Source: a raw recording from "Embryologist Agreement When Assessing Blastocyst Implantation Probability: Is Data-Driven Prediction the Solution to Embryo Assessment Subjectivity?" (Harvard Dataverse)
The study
Embryologists and a model graded time-lapse videos of human IVF embryos for implantation probability, and three embryologists gave Gardner scores. There are no treatment or control groups. This embryo's grade and outcome are not given.

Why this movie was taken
It is one of many routine incubator recordings collected for grading, not chosen for any event. It shows one living embryo in a round microwell (EmbryoScope-type incubator, inferred). Grey is label-free transmitted light at one focal plane, with no marker; the large bright ring is the well wall. 548 frames, about 15 min apart, run from 1.0 to 137.7 h on the instrument's clock (zero inferred to be insemination); frame 100 = 25.8 h, 300 = 75.8 h, 500 = 125.8 h. Pixel size, insemination method and culture conditions are unknown. Frames were resampled from 755. In frames 474-483 the well is empty (inferred: embryo taken out and put back). Labels were blanked, the image shrunk and contrast fixed, with no registration; abrupt whole-field shifts in position, focus or brightness are probably from the instrument or handling.

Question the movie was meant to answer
What can be seen of this embryo's development over the recording, and when, as a basis for grading it?

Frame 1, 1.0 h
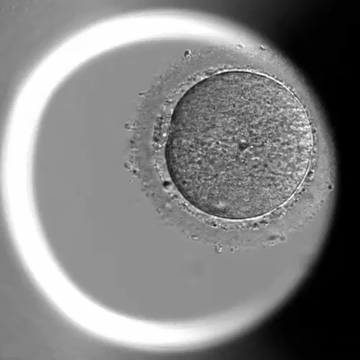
The system is a single human egg, about an hour after insemination if the clock starts there. A large granular cytoplasm, packed with mitochondria, membranes and maternal RNA and protein, is enclosed by the zona pellucida, the glycoprotein shell that appears here as a pale halo with small remnants, probably of cumulus-corona cells, on its outer edge. Between egg and zona lies a narrow perivitelline space holding granular material. The flattened granular body beside the egg, on the side facing the open well, is probably the first polar body, perhaps fragmenting.

In human eggs generally, sperm-triggered calcium oscillations complete meiosis II, a second polar body is extruded within a few hours, and two pronuclei form and later break down before first cleavage. Maternal stores drive the early divisions until the embryo's genome takes over around the 4- to 8-cell stage; compaction and blastocyst formation follow. The recording tests how far, how regularly and when this embryo passes those steps.

For now it is one round, undivided cell, with no pronuclei and no clear second polar body, as expected this early; fertilization cannot yet be confirmed. The small dark spot near its centre is probably a cytoplasmic inclusion. The near-absence of cumulus cells suggests denudation, consistent with ICSI but not proof.

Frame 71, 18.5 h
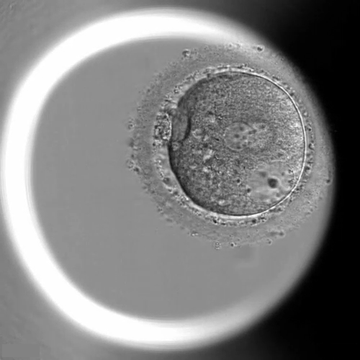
The egg has been activated and is now a zygote: two pronuclei lie pressed together near the centre, each a pale sphere with several dark nucleolar precursor bodies. A first pronucleus is visible by 10.2 h and both by 10.7 h, close together in the half of the egg away from the polar bodies; they enlarge and move inward together by 18.5 h. In human zygotes, sperm-derived microtubules and dynein bring the pronuclei together, probably the mechanism here.

A second granular body appears beside the first polar body between 5.5 and 6.2 h, probably the second polar body completing meiosis II. From about 10.7 h the egg surface beneath them encloses a lens-shaped indentation of uncertain origin. The egg has also contracted slightly, a common change in zygotes.

A round, smooth, granule-poor zone, almost a third of the egg's width, is visible near the centre from 1.5 h and drifts to the periphery by 6.7 h, carrying the dark inclusion seen at the start. It precedes the second polar body and both pronuclei, which argues strongly against a third pronucleus. A smooth endoplasmic reticulum aggregate, a round flat disc surrounded by mitochondria in affected oocytes (PMC8426629), fits its look; its sharp rim also allows a vacuole. The inclusion is probably a refractile body of lipid and dense granular material. The pronuclear envelopes have not broken down.

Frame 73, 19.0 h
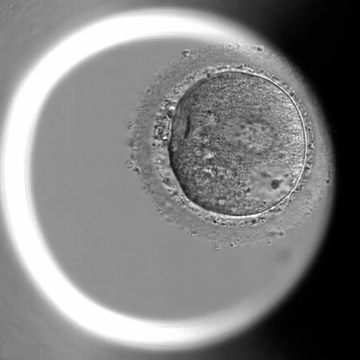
The zygote is still a single cell with its two pronuclei pressed together near the centre, and they are probably turning or shifting slightly against each other. The pronucleus nearer the polar bodies loses its crisp outline by 18.7 h, while the far edge of its partner is faintly traceable at 19.0 h. Dark nucleolar precursor bodies remain, so envelope breakdown is not established; it would also be early for most human zygotes. Several of these bodies now lie near the contact between the pronuclei. In human zygotes, chromatin and nucleoli often gather there near the centrosomes before mitosis, but tilt or focus could give the same view.

The indentation beneath the polar bodies looks thinner, either because the cortex is relaxing or because the cell has turned slightly. The smooth peripheral zone persists, now with a clearer curved border on part of its edge. A membrane-bound vacuole is therefore somewhat harder to dismiss than a reticulum aggregate, which has no limiting membrane. A third pronucleus remains unlikely, because the zone was present before the pronuclei formed.

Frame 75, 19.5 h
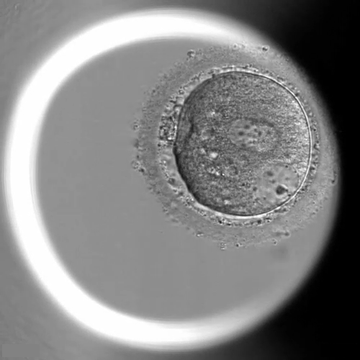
The zygote remains in the pronuclear stage, with the nuclear envelopes still in place. The pronucleus nearer the polar bodies regains a traceable edge at 19.2 h and keeps it at 19.5 h, so its blurring around 18.7 h was probably tilt or focus rather than early envelope breakdown. Its dark nucleolar precursor bodies change arrangement between frames and now lie spread through it, which weakens the earlier suggestion that they were gathering at the contact. The pair is probably being jostled or slowly turned by microtubules and cytoplasmic flow. Small refractile inclusions between the pair and the cortex come into view too, consistent with organelles drifting through the focal plane.

The smooth peripheral zone keeps its place and its curved inner border, and holds smaller dark spots besides the large one. These resemble nucleoli, but the zone is older than the pronuclei, so inclusions trapped in a reticulum aggregate or vacuole are the better reading. The indentation beneath the polar bodies changes from a slit to a kinked fold, perhaps through cortical movement or a slight turn of the cell.

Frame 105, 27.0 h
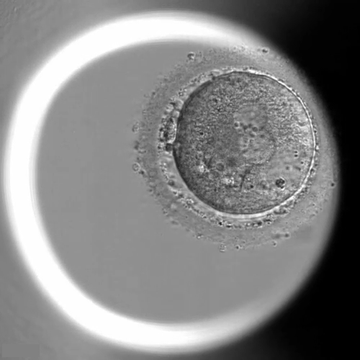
The zygote is getting ready for its first mitosis: the two pronuclei enlarge and polarise toward each other. Their nucleolar precursor bodies, scattered at 19.5 h, collect toward the contact from about 23 h and crowd along it by 25.7-27.0 h. The gathering that 19.5 h seemed to argue against has therefore now happened. In human zygotes, centrosomes and microtubules draw chromatin and nucleoli to this interface, which helps the two genomes enter one spindle together; the same is probably occurring here. The pair also turns relative to the cell. Both envelopes are sharp at 25.7 h and fainter at 27.0 h but still traceable, so breakdown is not established. Envelopes fade at about 25 h on average in human embryos (PMC13057345), so this zygote is already somewhat late if the clock starts at insemination.

The indentation beneath the polar bodies largely flattens by 24.5 h, suggesting cortical relaxation or turning. The smooth peripheral zone is hard to trace around 24 h but a broad pale area is back by 26 h, with the large inclusion as a granular clump at its edge. It has probably drifted through the focal plane rather than dispersed. That persistence is unusual for a reticulum aggregate, which is reported to disappear after fertilization (PMC7571684), so a vacuole stays in play.

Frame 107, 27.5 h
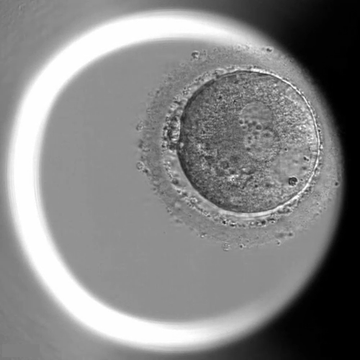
The zygote still holds its two pronuclei together and has not yet entered first mitosis. Both envelopes are traceable again at 27.5 h, clearer than at 27.0 h, so their faintness then was probably tilt or focus rather than the start of breakdown. Nucleolar precursor bodies in the pronucleus farther from the smooth zone stay lined along the contact, while those in its partner are more spread out. The two pronuclei may be polarised unequally, although bodies outside the focal plane could be missed.

The smooth peripheral zone remains a pale, organelle-poor area between the pair and the cortex, without a clear envelope in this plane. Its granular clump shifts slightly toward the cortex and smaller inclusions change position, while a round inclusion elsewhere barely moves. That suggests local cytoplasmic flow or cytoskeletal transport more than whole-cell turning. A dark crease in the cytoplasm also fades by 27.5 h, perhaps moving out of focus.

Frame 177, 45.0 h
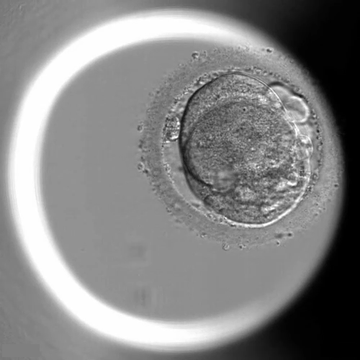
The embryo enters mitosis, divides, and fragments heavily on one side. Both pronuclei persist at 31.7 h and are gone by 32.0 h, so their envelopes have broken down to let the chromosomes share a spindle. A furrow cuts in at 34.5 h and two blastomeres lie side by side at 34.7 h. Human embryos average about 25 h for pronuclear fading and 28.5 h for two cells (PMC13057345), so this one is some 6-7 h late if the clock starts at insemination.

The smooth zone outlasts the pronuclei, round and sharply bounded, and passes with its clump into one blastomere, where it is a pale oval near the cortex until about 36.2 h. It is therefore not a re-formed nucleus; the smooth oval in the other blastomere may be one. The cortex dips beside the zone at 32.7 h, and blebs and fragments gather on this side from 34.7 h, so organelle-poor cytoplasm and weakly controlled cortical actomyosin may have favoured blebbing.

From 35.5 to 36.5 h a third granular lobe bulges beside that blastomere, but it has no separate outline by about 39 h. It was probably drawn back in, or slid out of view; a multipolar division with a third cell remains possible. The two large blastomeres then overlap by 45.0 h, with clear blebs in the perivitelline space, and many fragments persist. No second cleavage is evident.

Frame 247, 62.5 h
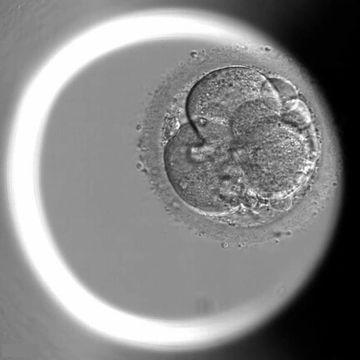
The embryo completes its second round of cleavage and then pauses at the four-cell stage. At 48.2 h it still holds two overlapping blastomeres, so no second cleavage was hidden at 45.0 h. Both begin to divide by 48.5 h and four large cells are outlined by 49.5 h, a nearly synchronous round. That is about 14-15 h after the first cleavage, against roughly 13 h from two to four cells in published averages (PMC13057345). This cycle is therefore normal to slightly long, and most of the embryo's lateness was already present when the pronuclei faded.

The daughters round up and slide into a compact packing by 56.7 h. The refractile clump that travelled with the smooth zone is now in one of the upper daughters, marking which cell inherited it; refractile bodies persist unchanged and can serve as lineage markers in human embryos (PMC7571684). A pale oval in another daughter at 53.7 h is probably an interphase nucleus. No further division is evident to 62.5 h, not unusual for a human four-cell stage, when the embryonic genome is beginning to take over. Fragments persist but look fewer, pushed into peripheral gaps as the cells rearrange.

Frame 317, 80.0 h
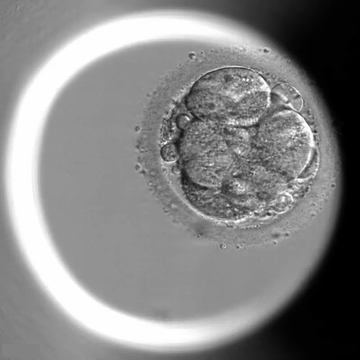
The embryo leaves its four-cell pause and starts a third round of cleavage, reaching at least six cells, though overlap prevents an exact count. The divisions are staggered: one lower cell is subdivided at 64.0 h, the upper cell splits at 64.7-65.0 h, and other boundaries change by 65.7 h. A remaining large cell gives way to two smaller ones by 70.0 h, probably the last of this round. The first of these divisions come about 15-16 h after the second cleavage, not an unusual cycle, so the embryo stays late without clearly falling further behind.

The large pale oval at 67.2-69.5 h is probably the old smooth zone rather than a nucleus. It is longer than a pronucleus was wide, about as broad as the zone in the zygote, and carries the same refractile clump on its edge. The zone has therefore probably been handed down through three divisions.

From 71.2 h the cells mostly rearrange. Their contacts broaden and some boundaries become harder to trace by 77.0-80.0 h, perhaps as E-cadherin adhesion strengthens, but the outline remains lobed, so compaction is not established. Clear fragments persist, and small round bodies stand out near the polar bodies at 80.0 h, either displaced remnants or new fragments.

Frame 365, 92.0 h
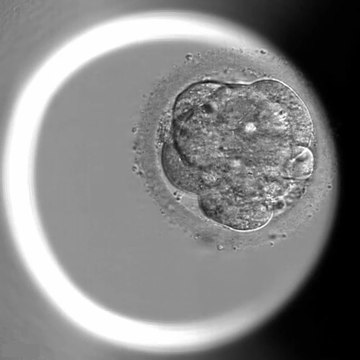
The embryo completes a fourth round of cleavage and then compacts into a morula. At 82.0 h the upper cell shows a new internal boundary, and by 84.0 h smaller rounded cells crowd the periphery. By 86.0 h there are probably ten or more, though overlap prevents a count. This comes about 16 h after the third round.

From 88.0 h the cells flatten together, and by 90.0 h most boundaries have vanished into one smoother mass. In human and mouse embryos, cortical actomyosin tension and E-cadherin adhesion drive this step, probably also here. The contacts blurring at 77-80 h were not lasting compaction, since cells stood out again at 84.0 h. Compaction falls within the usual human window, so cleavage delay has not held it back.

Compaction is incomplete: a clear, pale cell or large fragment stays outside the mass, and at 92.0 h two lobes bulge beside a widened perivitelline gap, either poorly integrated cells or cells dividing or relaxing.

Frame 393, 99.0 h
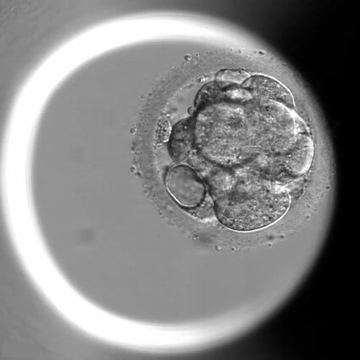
The morula loosens, then re-compacts around a central core, leaving several cells or fragments outside. By 93.2-94.2 h the lobes seen at 92.0 h have become separate rounded cells, so the compaction at 90.0 h was transient and relaxation was under way. Human morulae can loosen when cells round up for mitosis or adhesion weakens; some divisions are likely here, but overlap prevents a count.

Two large central domains stay distinct through 96.7 h, then their boundary fades into one mass by 97.7-99.0 h, probably as E-cadherin contacts and cortical tension rebuild. The embryo also draws away from part of the zona, leaving pale and granular cells at its edge.

One excluded cell near the polar bodies gains a clear, sharp-edged cavity, small at 95.5 h and expanding quickly to 97.7 h, then little further. It is probably a fluid-filled vacuole, perhaps fed by ion pumping and osmosis, though a swollen fragment is possible. Its place outside the core argues against a true blastocoel.

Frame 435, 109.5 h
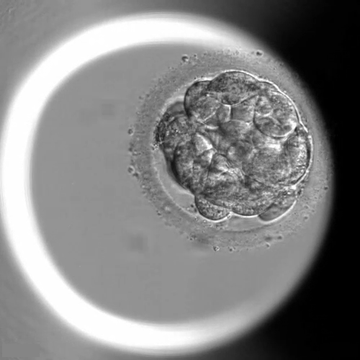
The morula becomes a more finely subdivided, rounder embryo and probably starts to cavitate. The large central domains are crossed by thin polygonal boundaries by 104.2 h, so further divisions are likely, though overlap prevents a count. Angular pockets open between inner cells from 106.0 to 107.7 h, are lost from view at 108.0-109.0 h while the embryo looks solid again, and reappear by 109.5 h. Early pockets may have emptied and refilled, since a leaky epithelium cannot hold fluid, or the embryo may have turned so that other cells filled the plane. In mouse and other mammalian embryos, outer cells seal with tight junctions and pump sodium inward, and water follows, partly through aquaporins; the small pockets then merge into a blastocoel. Gaps from loosening contacts could look similar, and with no single cavity, expansion or zona thinning, a blastocyst is not established. If this is cavitation, its start is near or slightly later than usual.

The excluded cell's cavity shrinks by 100.7 h and leaves a wrinkled remnant by 102.5 h, supporting a transient vacuole or swollen fragment. Another clear-sided peripheral body stands out at 102.5-104.2 h and is gone from view by 106.0 h. Lobed cells at the margin still look poorly integrated.

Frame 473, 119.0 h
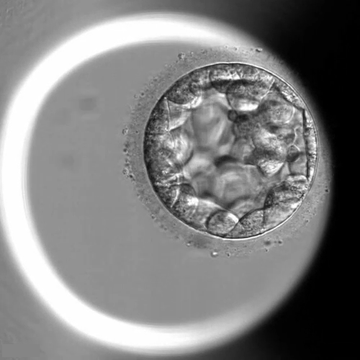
The embryo becomes a blastocyst: the angular pockets of 109.5 h give way to one cavity by 111.0 h, confirming that they were early cavitation. The cavity enlarges quickly to 112.7 h, pressing the embryo against the zona. Sodium pumping and tight-junction sealing by the outer cells probably drive this, with fluid pressure stretching the wall.

Expansion is then interrupted by a brief contraction. Between 116.5 and 117.0 h the cavity visibly shrinks, part of the wall pulls off the zona, and the embryo's diameter falls by roughly 5-8%, up to about a fifth in volume. It refills by 118.0 h and is slightly larger than before at 119.0 h, with at most slight zona thinning. Many human blastocysts contract and re-expand; this falls well short of the 50% loss often used to define collapse (PMC10546075). A transient leak between wall cells, perhaps as one rounds for mitosis, is a likely cause; wall cells bulge inward at 117.5-119.0 h.

Outer cells flatten into a trophectoderm of fairly few, large cells. Most marginal lobes are drawn into the wall or squeezed against the zona, so many were better integrated than I suggested. The inner cells gather on one side as a probable inner cell mass, but individual cells remain distinct and spaces show behind the cluster, so it looks loosely packed, although its attachment may lie outside the focal plane. Early lateness has not prevented blastocyst formation on day 5.

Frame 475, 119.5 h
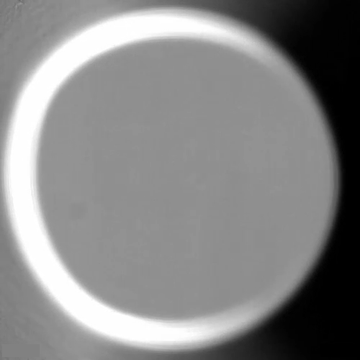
The blastocyst is no longer in the well at 119.2 or 119.5 h, so this interval shows nothing of its development. It had filled its zona at 119.0 h. The embryo, the zona and the adhering remnants vanished together between neighbouring frames, leaving no debris. Hatching would leave an empty zona, and degeneration would leave cell remains, so removal by an embryologist is by far the likelier explanation.

The reason is unknown. Day 5 is a common time for closer inspection, medium change or biopsy, but none of these is shown. Outside the well, trophectoderm cells presumably go on pumping and dividing, unseen. In other blastocysts, handling, cooling, osmotic change or a breach of the wall can let cavity fluid escape and the cavity collapse. The loosely packed inner cells and tightly filled zona at 119.0 h are therefore the baseline for judging the embryo if it returns. A change in its orientation then need not be biological.

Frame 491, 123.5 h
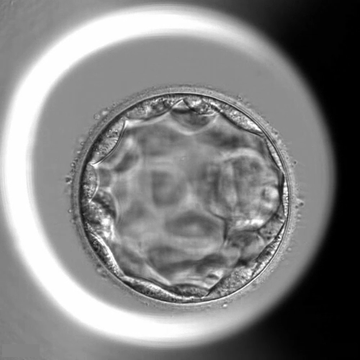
The blastocyst is back in the well by 121.7 h, intact and expanded, so its outer wall is still sealed and holding cavity fluid. Its diameter is about 11% greater than at 119.0 h, over a third in volume, so it gained fluid overall while away; whether it collapsed and refilled in between cannot be told. No opening in the zona is visible in this plane, but one elsewhere is possible. It then expands fast, by about 8-9% in diameter to 123.5 h, or more than a quarter in volume, while the zona thins. Continued sodium pumping and water entry probably drive this.

The trophectoderm is stretched into granular, spindle-shaped cells against the zona. Large blurred polygons across the cavity are probably wall cells seen face-on above or below focus, supporting a layer of fairly few cells. One or two rounded wall cells still bulge inward opposite the cluster, without clear division.

The probable inner cell mass now forms a more cohesive, rounded cluster against the wall, so the loose packing at 119.0 h may partly have reflected viewing angle, though real compaction while unseen is possible. Its cavity-facing edge becomes folded and less sharp by 123.5 h, through either cell rearrangement or tilt. A thin strand beside it is probably a stretched cell process or contact.

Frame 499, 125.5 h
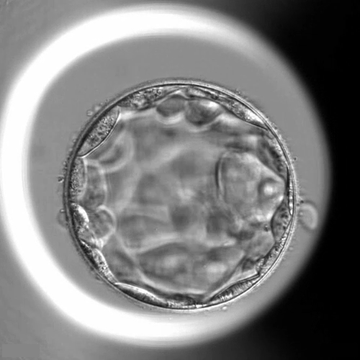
The blastocyst keeps expanding, at a somewhat slower pace than just after its return, probably because sodium pumping and water entry outpace leakage through a well-sealed trophectoderm. Its diameter grows by about 6% in 2 h, roughly a fifth in volume, and the zona is now visibly thinner.

The trophectoderm is probably adding cells at the same time. A single rounded wall cell persists to 125.0 h, when a dark patch inside it may be condensed chromosomes, and is replaced by two neighbouring bulges at 125.2 h. Another, opposite the inner cells, rounds up and yields a smaller rounded cell beside an elongated one at 125.5 h. Both look like mitoses, though focus could contribute. This supports the earlier guess that bulging cells were rounding to divide.

A pale body swells outside the zona near the inner cell mass from about 124.0 h, close to where small remnants had sat since the embryo's return. It may be a trophectoderm bleb escaping through a small opening, natural or made while out of the well, but no gap is visible and a swelling remnant is possible.

The inner cell mass stays a distinct cluster, with a clearer cavity-facing edge, so its blurred fold at 123.5 h was temporary.

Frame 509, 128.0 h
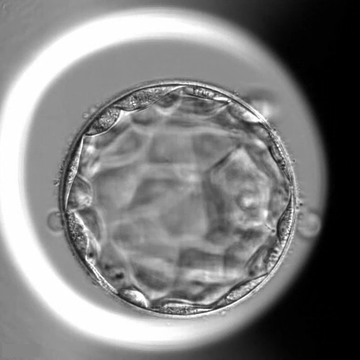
The blastocyst briefly contracts and then recovers. Its diameter peaks at 125.7 h, falls by about 5% by 126.2 h, roughly 15% in volume, and climbs back by 127.7-128.0 h, ending only about 2% wider than at 125.5 h. Such a fast loss is too quick for slower pumping alone and points to cavity fluid leaking through the wall, perhaps with active contraction, before junctions reseal and pumping refills it. Weak contractions, under 20% of volume, are distinguished from true collapse and may even aid hatching (PMC10546075).

The trophectoderm is probably becoming a finer sheet. The paired bulges seen at 125.5 h, joined by a third at 125.7-126.0 h, flatten into the wall by 128.0 h, as daughters do when they re-spread after mitosis. Rounding cells could loosen junctions and allow such a leak, but this is a guess. Polygons across the cavity stand out more clearly, though focus may contribute.

The inner cell mass changes from a rounded to an angular outline between 125.5 and 126.2 h, and its bright inclusion shifts away from the wall. Part of this precedes the contraction, so the embryo may also have tilted.

A second pale body appears outside the zona by 125.7 h, and one opposite the inner cell mass enlarges steadily. Three separate sites weaken the idea of a single opening. Trophectoderm blebs passing through several small channels are possible, as are swelling remnants; hatching is not established.

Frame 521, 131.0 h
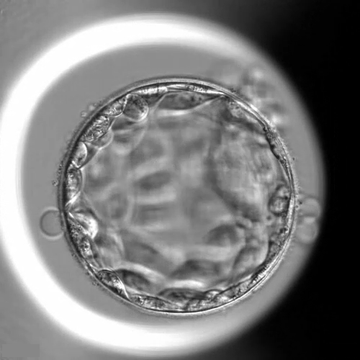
The blastocyst expands and then gently contracts while its trophectoderm divides. Its diameter rises by about 5% to 130.0 h, then slips back by nearly 3% by 131.0 h, leaving a net gain of about 2%. This second weak contraction is slower than the one at 126 h, so leakage probably only modestly exceeds pumping. A wall cell seen face-on beside the inner cell mass domes up at 128.5 h, appears subdivided at 129.0 h and re-spreads by 129.5 h, probably a mitosis. Opposite the well opening, the wall that held a few long cells at 128.0 h carries a row of smaller, rounder ones by 131.0 h, suggesting several more divisions, though cells turning into focus, or bunching as the wall slackens, could add to the count.

The inner cell mass loses its angular corner between 129.0 and 130.0 h and becomes a broader cluster with a blurrier edge. Zona remnants stay in place, so it probably reshaped or shifted inside the zona, or left focus.

The body opposite the inner cell mass swells into a clear, thin-walled vesicle, and the other two sites become paired or clustered. Such growth favours trophectoderm blebs over passive remnants, but no channel is visible and hatching remains unestablished.

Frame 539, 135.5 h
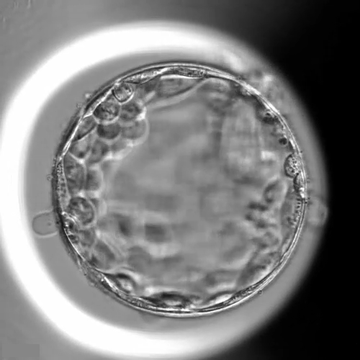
The blastocyst resumes expansion after its weak contraction. Its diameter grows by roughly 7-9% in 4.5 h, over a fifth in volume, and the zona thins further. Continued sodium pumping and water entry through the trophectoderm probably drive this. Growth is not smooth: at about 134.5 h the diameter dips by roughly 3% within one frame and recovers by about 135.2 h, another small leak or contraction.

Opposite the inner cell mass, the single row of rounded cells becomes a sharply outlined group two to three cells deep, starting at one end by 133.2 h and broadening by 134.7 h. Divisions may contribute, but the face-on polygons beside them fade at the same time, so much of the layering could be curved trophectoderm seen obliquely as the embryo expands or turns. A second group of inner cells is possible. The probable inner cell mass remains a blurred domain and cannot be judged reliably.

The clear vesicle outside the zona becomes two-lobed by 133.0 h; its larger outer lobe is gone by 134.5 h, about when the embryo dips, and the remaining lobe turns irregular and fainter. The coincidence could mean the vesicle is continuous with the wall, but one event cannot show it. The pair near the inner cell mass dwindles too. Such reversibility fits blebs that shrink or rupture, while hatching remains unestablished.

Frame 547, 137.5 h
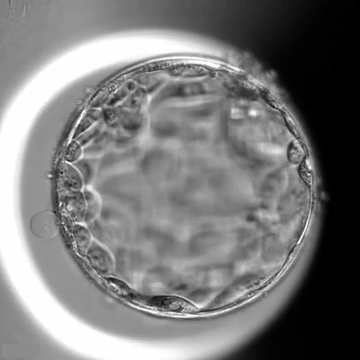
The blastocyst keeps expanding almost to the end of the recording: its diameter grows by about 3-4% in 2 h, roughly a tenth in volume, mostly by 137.0 h before levelling off. Fluid entry therefore still exceeds leakage overall, and the stretched trophectoderm stays sealed enough to hold pressure.

Opposite the inner cell mass, much of the layered group opens into a single row of large, domed cells against the zona by 137.5 h. This supports obliquely viewed trophectoderm, with cells spreading as the wall stretches. The well-side end stays clustered, granular and tethered to the wall by strands, so a small second group of inner cells remains possible. A few cells there round up at 135.7-136.2 h, without clear division.

The clear vesicle outside the zona becomes round and larger again, while the one near the inner cell mass dwindles to granular remnants. Independent swelling and shrinking fits separate blebs; no breach or hatching is visible. The embryo ends as an expanded, unhatched blastocyst, its inner cell mass too blurred to grade reliably.

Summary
A human egg uses maternal stores to divide inside its zona, then adhesion and fluid pumping turn its cells into a blastocyst. This egg was activated: a probable second polar body appeared by 6.2 h, and two pronuclei were visible by 10.7 h, polarised toward each other by 25.7-27.0 h and faded between 31.7 and 32.0 h. It split in two at 34.5 h with one-sided fragmentation and reached four cells at 48.5-49.5 h, at least six by 68.2 h and probably ten or more by 86.0 h. The embryo compacted at 90.0 h, loosened by 93-94 h and re-compacted by 97.7-99.0 h, leaving some cells or fragments outside. Pockets opened from 106.0 h, were briefly lost from view, and gave way to one cavity by 111.0 h, probably through sodium pumping and water entry across a sealed trophectoderm. The blastocyst contracted weakly at 116.5-117.0 h and refilled. It was absent from 119.2 to 121.5 h, almost certainly removed, and was back intact and larger by 121.7 h. From 123.5 to 137.5 h its diameter grew by about a quarter, nearly doubling its volume if spherical, with further weak contractions at about 126, 130-131 and 134.5 h, while trophectoderm cells probably divided and the zona thinned. It ended expanded and unhatched.

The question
The movie answers it partly. Major stages and their timing are clear: two pronuclei (10.7-31.7 h), two cells (34.5 h), four cells (49.5 h), compaction (90.0 h), cavity (111.0 h) and late expansion (121.7-137.5 h). First cleavage was about 6 h later than a published mean of 28.5 h (PMC13057345) if the clock starts at insemination, yet the blastocyst formed on day 5. Favourable features are strong expansion and a continuous trophectoderm; less favourable ones are fragmentation, the late first division, incomplete early compaction and, less certainly, repeated weak contractions. Cell counts after four cells are limited by overlap. The inner cell mass looks cohesive at 123.5 h but is too blurred to grade at 137.5 h. Neither chromosome content nor implantation can be seen.

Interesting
1. A smooth, organelle-poor zone was present from 1.5 h, before the pronuclei, outlasted their breakdown and passed with a refractile body into one blastomere, on the side that fragmented; it was probably still present at 69.5 h. It could be an unusually lasting reticulum aggregate, since these are reported to disappear after fertilization (PMC7571684), or a vacuole, and it may weaken cortical control; a multipolar division is an alternative cause of the fragments. The inheritance is fairly sure, the identity and cause unsure. Reticulum, membrane, actin and spindle imaging in donated research zygotes could test it.

2. The delay had accrued by pronuclear fading, about 7 h later than a published mean of 25 h; the second cycle took 14-15 h, only slightly long. A pre-mitotic checkpoint, perhaps responding to DNA damage, could act once and then release. The timing is fairly sure if time zero is right, the mechanism a guess. Comparing damage markers, and checkpoint inhibition, in research zygotes would help.

3. Vesicles outside the zona appeared about 2 h after the embryo's return, swelling and shrinking independently, and one lost its outer lobe about when the blastocyst dipped at 134.5 h. They may be trophectoderm blebs passing through channels, natural or made during handling; swelling remnants remain possible. Confidence is moderate, and a link to the contractions is a guess. Membrane labelling with three-dimensional imaging, comparing handled and undisturbed embryos, could test it.

